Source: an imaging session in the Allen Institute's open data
# Three bursts for one drop of water: a motor cortex neuron that answered a tone, restarted unprompted and paused for licking

In this session a thirsty mouse could get water only through one neuron in its motor cortex. The brighter the cell's calcium signal, the faster a spout slid towards the mouth. Such experiments are meant to show a cell learning to become more active. This cell did not. Its signal averaged 38% above its resting level before the task began and 39% during it.

What the task gave the cell was a schedule. On a typical trial it burst three times. The first burst followed the starting tone within about a tenth of a second. The second came seconds later with no cue, often brought a partner cell with it, and did most of the work. Then the cell broke off as licking began, and burst a third time while the mouse drank, when activity could earn nothing more. The tone burst lasted through the whole session. Near the end the self-started burst came later, the cell dimmed, and the mouse began to fail.

## The circuit and the task

The cells lay 150 µm deep in primary motor cortex, in upper layer 2/3. This layer combines input from the thalamus and other cortical areas with dense local connections, and passes the result to the deeper neurons that command movement. The mouse was a 90-day-old male, six days into water restriction and so probably early in training. It carried a Cas9 gene, but the records name no gene edit, calcium indicator or targeted cell type.

A two-photon microscope followed the conditioned cell, the one wired to the spout, and 34 hand-picked neighbours at 58 frames per second. About 100 seconds without a task came first, then 69 trials in 11.5 minutes. A tone opened each trial, and the cell had ten seconds to bring the spout 7 mm. A lick at the arrived spout released water. About three seconds later the spout withdrew, provided the cell was not bursting, a rule that delayed seven trials. The next tone followed about 0.75 seconds after the withdrawal began. The gain, meaning spout speed per unit of brightness, was cut by trial 5 and again by trial 16, by 36% in all. The mouse earned 63 rewards.

Signal sizes below are percentages of each cell's resting brightness. A burst means a large, fast calcium rise; single spikes were not resolved. Licks were registered only when the tongue touched the spout.

In published work on this task, conditioned cells raise their activity within tens of trials while most neighbours change little (Daie and colleagues, 2026, preprint). Those cells were deliberately chosen to respond weakly to the tone. This one was the opposite kind.

## 1. The tone fired the cell whenever it was quiet

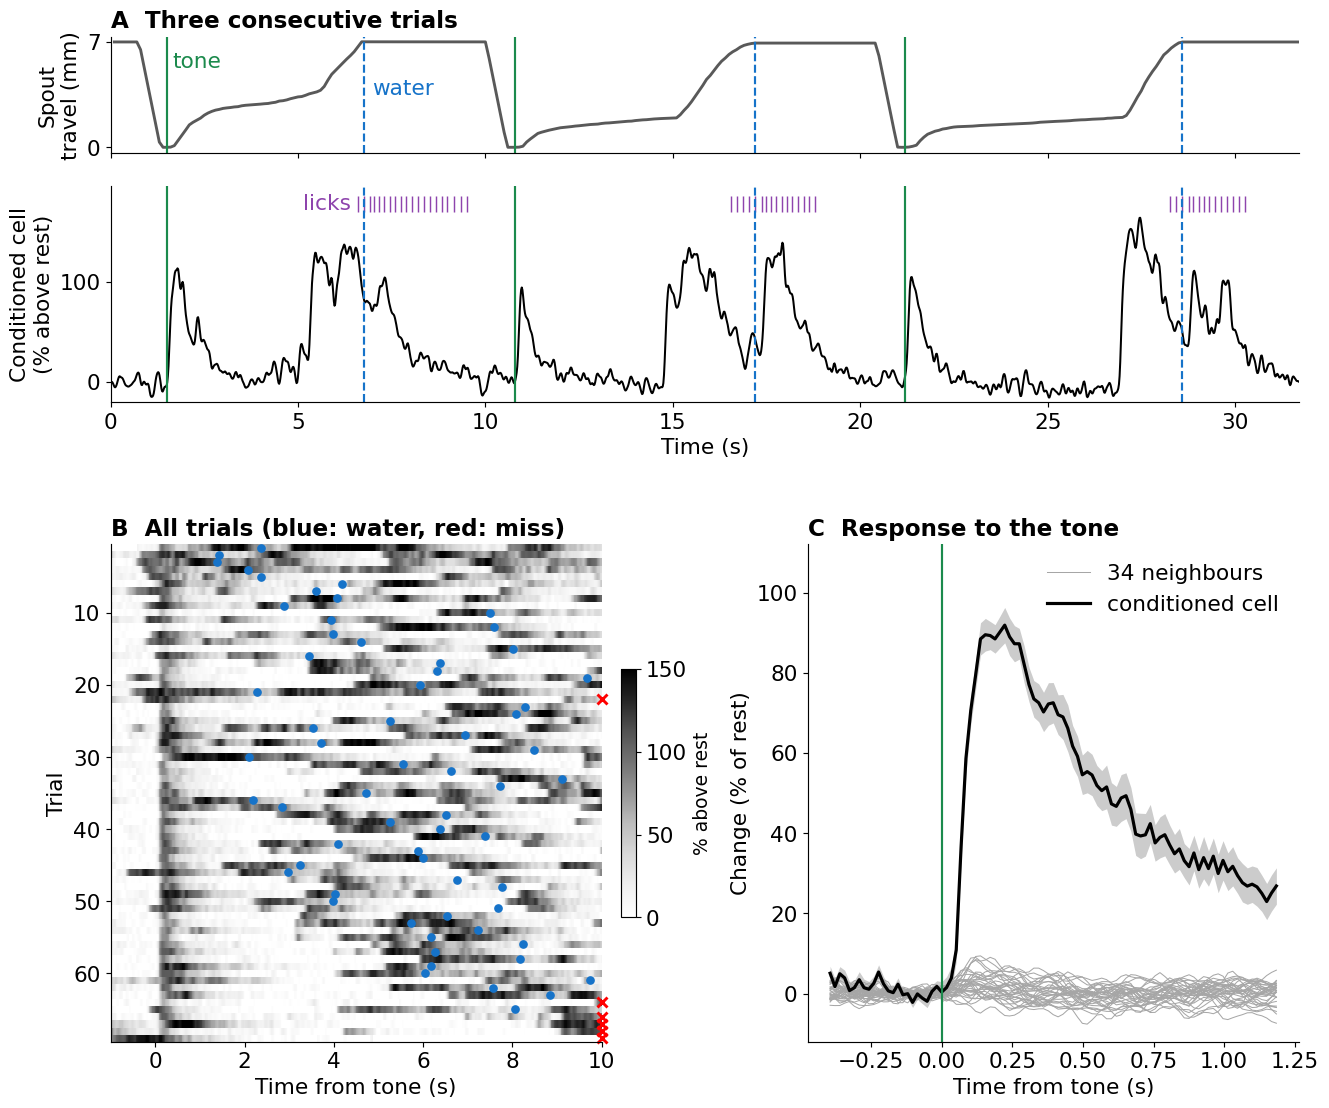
The cell was quiet just before the tone on 52 trials, and on all 52 it rose by more than 25%. At random quiet moments such a rise occurred 12% of the time. The median response was 89%. It reached half height about 80 ms after the tone (70 to 130 ms, allowing for clock uncertainty) and varied from trial to trial by only 19 ms, about one imaging frame. This is the vertical stripe in panel B.

The neighbours barely joined in, although most gave only weak signals at any time. Nine of the 34 rose reliably and one fell, but no average response peaked above 10%, small enough to come from surrounding axons and dendrites. A flash of stray light or a jolt of the brain would hardly single out one cell in this way. Licking is an unlikely cause: the spout was out of reach, and a neighbour that reliably accompanied licking stayed flat. Nor is the spout's approach a likely trigger: it had moved about 0.005 mm when the rise began.

The response was there on the first trial, and neither its size nor its delay showed a trend across the session, although the three weakest responses all fell within the first 15 trials. It was useful but insufficient. At the final gain, the first second of a trial delivered a median 19% of the spout's journey.

Activity just before the tone, around the spout's withdrawal, did become rarer. It appeared on 12 of the first 22 trials that followed a withdrawal, but on only 5 of the remaining 46 (p = 0.01 for the trend across trials). That could be habituation to the withdrawal, or part of a general settling down.

Fast responses to a go tone are known in motor cortex. In a neighbouring premotor area they begin within about 25 ms and arrive from the midbrain through the thalamus (Inagaki and colleagues, 2022). A strong input of that kind is a plausible source here. A quick tone-evoked twitch, which this cell might drive or sense, would look the same.

## 2. A second burst, with little warning, set the length of the trial

After the tone burst the cell usually sank back towards rest, and the spout nearly stopped. On 65 of 69 trials a second burst followed, often in several surges. It began a median 3.4 seconds after the tone, with the middle half of trials spread from 1.9 to 4.8 seconds. The spout covered the remaining 70% or so of its journey in a median 2.1 seconds. Because the wait varied more than this final run, it largely fixed the time of arrival (rank correlation 0.82).

Little announced the burst. In the preceding half second at most one neighbour, the partner described below, crept up, by about 3%. Together the neighbours predicted the burst 0.2 seconds ahead no better than chance on held-out trials, once time since the tone was allowed for.

The recent past mattered little. With the slow trend across the session set aside, the wait was not reliably related to the previous wait (correlation 0.11) or the cell's activity after the previous outcome (0.09). Larger tone bursts tended, weakly, to be followed by shorter waits.

An abrupt start at an irregular time suggests that the decision to act was made elsewhere and reached this cell as a sudden input. That is a guess. A local build-up could easily hide among the many cells that were not recorded.

## 3. A partner cell favoured the self-started bursts

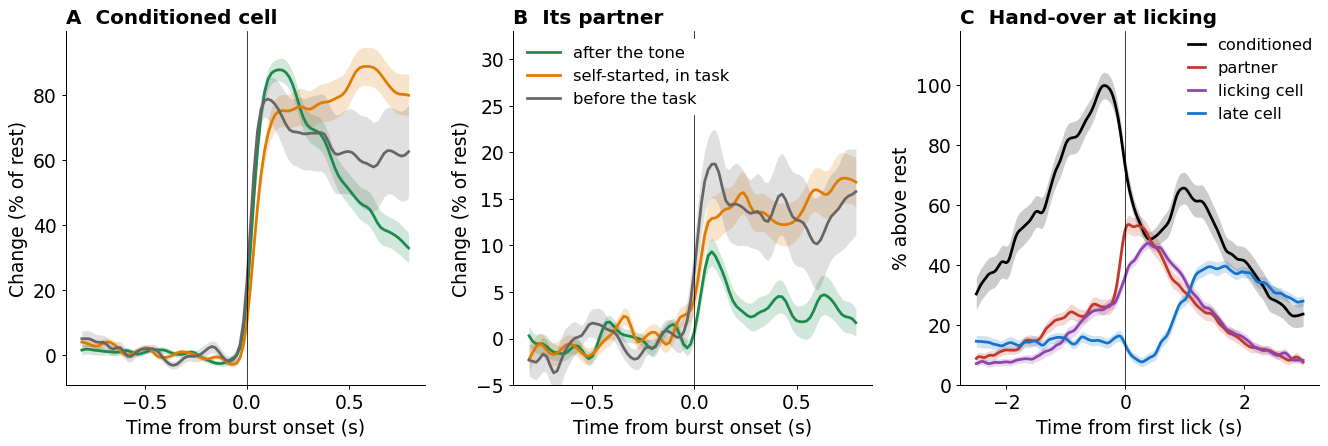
Over their first 0.4 seconds the two bursts were about equal in the conditioned cell: 79% after the tone and 73% when self-started. One neighbour, called the partner here, treated them differently. It rose by an average 14% with self-started bursts, clearly joining about half of them, and by only 5% with tone bursts (p < 0.001), giving a brief blip in place of a sustained rise. The self-started bursts compared here were free of lick contacts, and the brain's average depth changed by less than 1 µm as they began. Light spilling from the conditioned cell cannot explain the difference, because it would have been about the same for both.

The pairing was older than the task. In the period before the first trial, the conditioned cell already produced about 13 bursts a minute, and the partner rose by 15% with those that started from quiet. The bursts that earned water therefore resembled, in size and in company, ones the circuit was already making for free.

Such partners were rare. No other neighbour rose by more than 8% with self-started bursts. The partner was singled out after the fact, so its agreement between the two recording periods is the better evidence.

One explanation is that two inputs converge on the conditioned cell. One carries the tone and reaches the partner weakly. The other, perhaps tied to a movement the mouse makes of its own accord, drives both. But self-started bursts also lasted longer (panel A), so the partner may partly be following sustained firing. Allowing for the bursts' shape and time in the session left about two thirds of the difference.

## 4. The cell that brought the water broke off at licking

As licking began, activity passed from one set of cells to another (panel C above). The conditioned cell peaked about 0.4 seconds before the first lick touched the spout. It then fell from 97% above rest to 51% within 0.8 seconds, and it fell on 60 of 63 rewarded trials. The peak is expected, since a burst is what brought the spout within reach, and bursts end anyway. But from equally high levels without licking the cell fell only to 78%. Fresh rises, which came 0.94 times a second shortly before licking, came 0.23 times a second between the first lick and the water.

The partner now parted company with the conditioned cell and jumped to its own peak at the first contact, 42% above its level a few seconds earlier. A second neighbour, the licking cell, rose by 37% and peaked slightly later. Both exceeded their pre-tone level on all 63 trials. A third, the late cell, rose by 24% one to two seconds after the water, although a quarter to two thirds of that rise was shared with the rest of the field and may be an alignment artefact. For each of the four cells, the average time course around reward correlated at 0.95 or more between the two halves of the session.

The interruption may have been costly. The tongue usually first touched the spout with about 0.4 mm still to go, and on 17 trials the mouse licked for 0.6 to 3 seconds before any water came. On those trials, however, the cell was already weaker before the first contact.

One plausible mechanism is that the licking circuit inhibits the conditioned cell through local interneurons. Another is that the cell belongs to a different movement, which the mouse drops in order to lick. The decline begins before tongue contact, so touch at the spout is unlikely to start it.

Licking also shifted the brain about 8 µm in depth, which could exaggerate these changes. The licking cell withstood that test: it stood at 22% during licking without a depth shift, and at 6% during the few shifts without licking. The partner was less clean, at 22% and 18%. The conditioned cell could still exceed 120% during large shifts, so they did not simply take it out of focus.

## 5. The cell burst again while the mouse drank

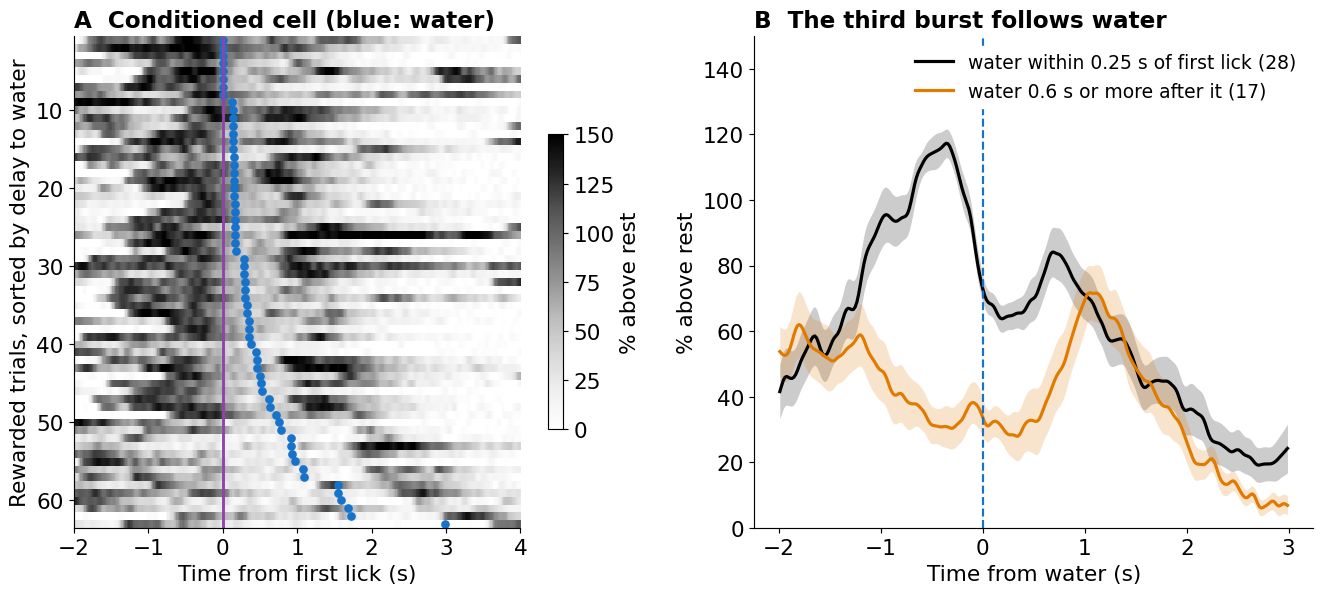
On 51 of the 63 rewarded trials the conditioned cell restarted after licking had begun. So active a cell also rose in about 70% of equally long random stretches; what marks this third burst is its timing, between two lulls. It had a median size of 91%, similar to the tone burst, and began a median 0.46 seconds after the water, always before the licking bout ended. The spout was usually standing still by then, and the activity earned nothing. Even so it did not fade, appearing on 17 of 21 rewarded trials in each third of the session.

When water followed the first lick almost at once, the burst began 0.68 seconds after that lick. When water was delayed by 0.6 seconds or more, it began after 1.39 seconds. The average signal peaked 0.7 and 1.1 seconds after the water in the two groups. Part of this link is built into the task, because a cell that stayed quiet itself delayed the water.

Nor is the burst a pure reward signal. Each second of delay in the water went with a burst only about 0.6 seconds later (95% range 0.2 to 0.9). Six of the 51 bursts began before the water. On both missed trials in which the mouse licked, the cell also burst with no water at all.

A reasonable guess is that the cell is held down while the tongue reaches for the spout and released when the mouse changes to lapping and swallowing, a change that water usually brings about. Afterwards the cell went nearly silent. From 1.3 to 3 seconds after the water it produced 0.09 rises a second, against a session average of 0.41.

## 6. The task rearranged the cell's activity without increasing it

The cell averaged 48% above rest over the first 15 trials, when its resting level was least certain, 38% over the next 36 and 35% over the last 18. Its activity in the second before reward, where published conditioned cells gain most, showed no trend (correlation with trial number −0.06). Neither cut in gain drew a lasting increase.

It had little need to change. Played through the final reward rule at mid-session brightness, the cell's activity from before the task would have earned water in 80 to 90% of ten-second windows. Its activity during the task would have done so in 95%, even with random starting times. The gap rests mostly on one long silence in the brief pre-task period, so it does not establish an improvement.

A high success rate was therefore weak evidence of learning. If plasticity is driven by the difference between rewarded and unrewarded attempts, a cell that succeeds on 62 of its first 63 trials gives the circuit little to learn from. The indicator may compress the strongest firing, but there was room for more activity: the cell's peaks reached about 150%, and it spent under 2% of the task above 140%.

## 7. The session ended with a later burst from a dimmer cell

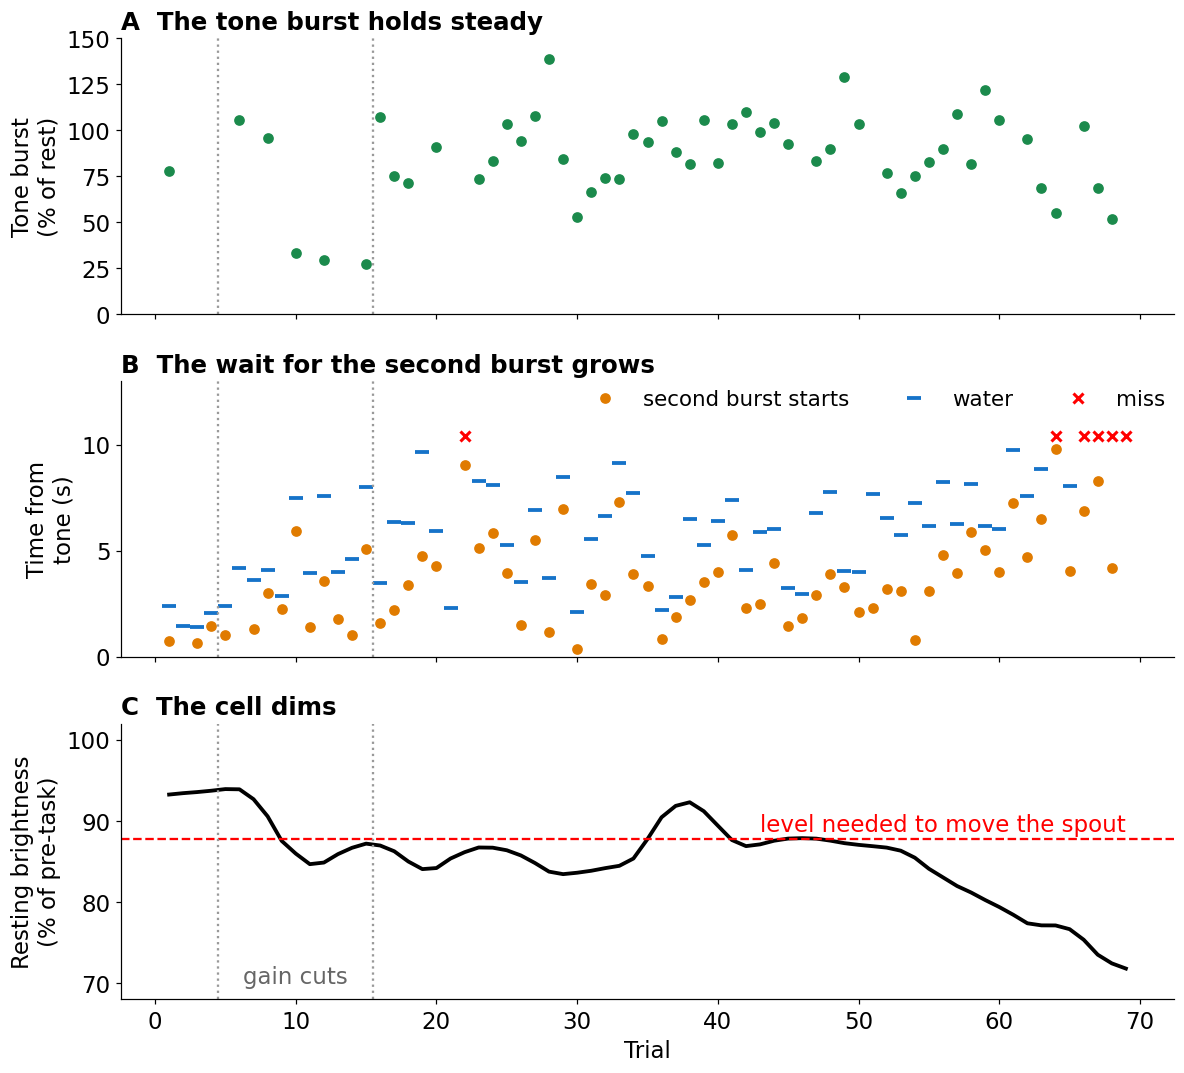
Five of the last six trials were misses, although in the final one imaging stopped halfway and left the cell no way to move the spout. Two things had changed. The first was in the cell's behaviour. The median wait for the second burst grew from 3.3 seconds in mid-session to 4.7 in the last 18 trials (p = 0.004), a late change more than a steady trend (p = 0.09 across all trials at the final gain). The short waits of the first 15 trials, a median 1.5 seconds, are not comparable: they came mostly when the cell was already active before the tone, and the gain was higher. The tone burst carried on, including on missed trials. A fading urge to act, with the sensory trigger intact, would fit this pattern. Against simple satiety, the mouse still gave about 13 licks per reward late in the session, compared with 11 at the start.

The second change was optical. By the last six trials the cell's resting brightness had fallen to 74% of its pre-task value, while the brightness needed to move the spout stayed fixed. Compared with mid-session, dimming removed about 40% of the drive that the same relative activity would have supplied. Of the four late misses that were fully imaged, an estimated two would have succeeded at mid-session brightness, one only just, and three at the original brightness.

The neighbours dimmed too, unevenly, ending at between 39% and 104% of their starting brightness. That points to a change in focus or in the light path more than to a change in the neurons. The mouse was probably being asked for more just as it was offering less.

## What the rest of the field can and cannot say

Twenty-seven of the 34 neighbours changed reliably at the first lick, 12 upwards and 15 downwards. Most changes were under 10%, and they cannot be separated from brain movement.

Most neighbours also brightened and darkened together in plateaus lasting seconds. This shared signal made up 42% of their variance and resembled a cortical arousal state. But it often switched off within a frame or two, whereas the conditioned cell's tone burst took about 0.4 seconds to fall by half. Of its largest jumps, 63% came just after the microscope's once-a-second check of brain position, against 15% by chance, so it most likely reflects realignment of the tissue and the measuring regions. The conditioned cell was almost independent of it (correlation 0.08).

The firm biology thus rests on a few strongly active cells in one mouse, with no measure of limb movement, whisking or pupil size. Within those limits, the session suggests that the signal an interface reads as a single command can have several origins. This neuron answered a sound, joined a self-started pattern it already shared with a neighbour, and gave way to licking. The spout could not tell which of these was moving it.

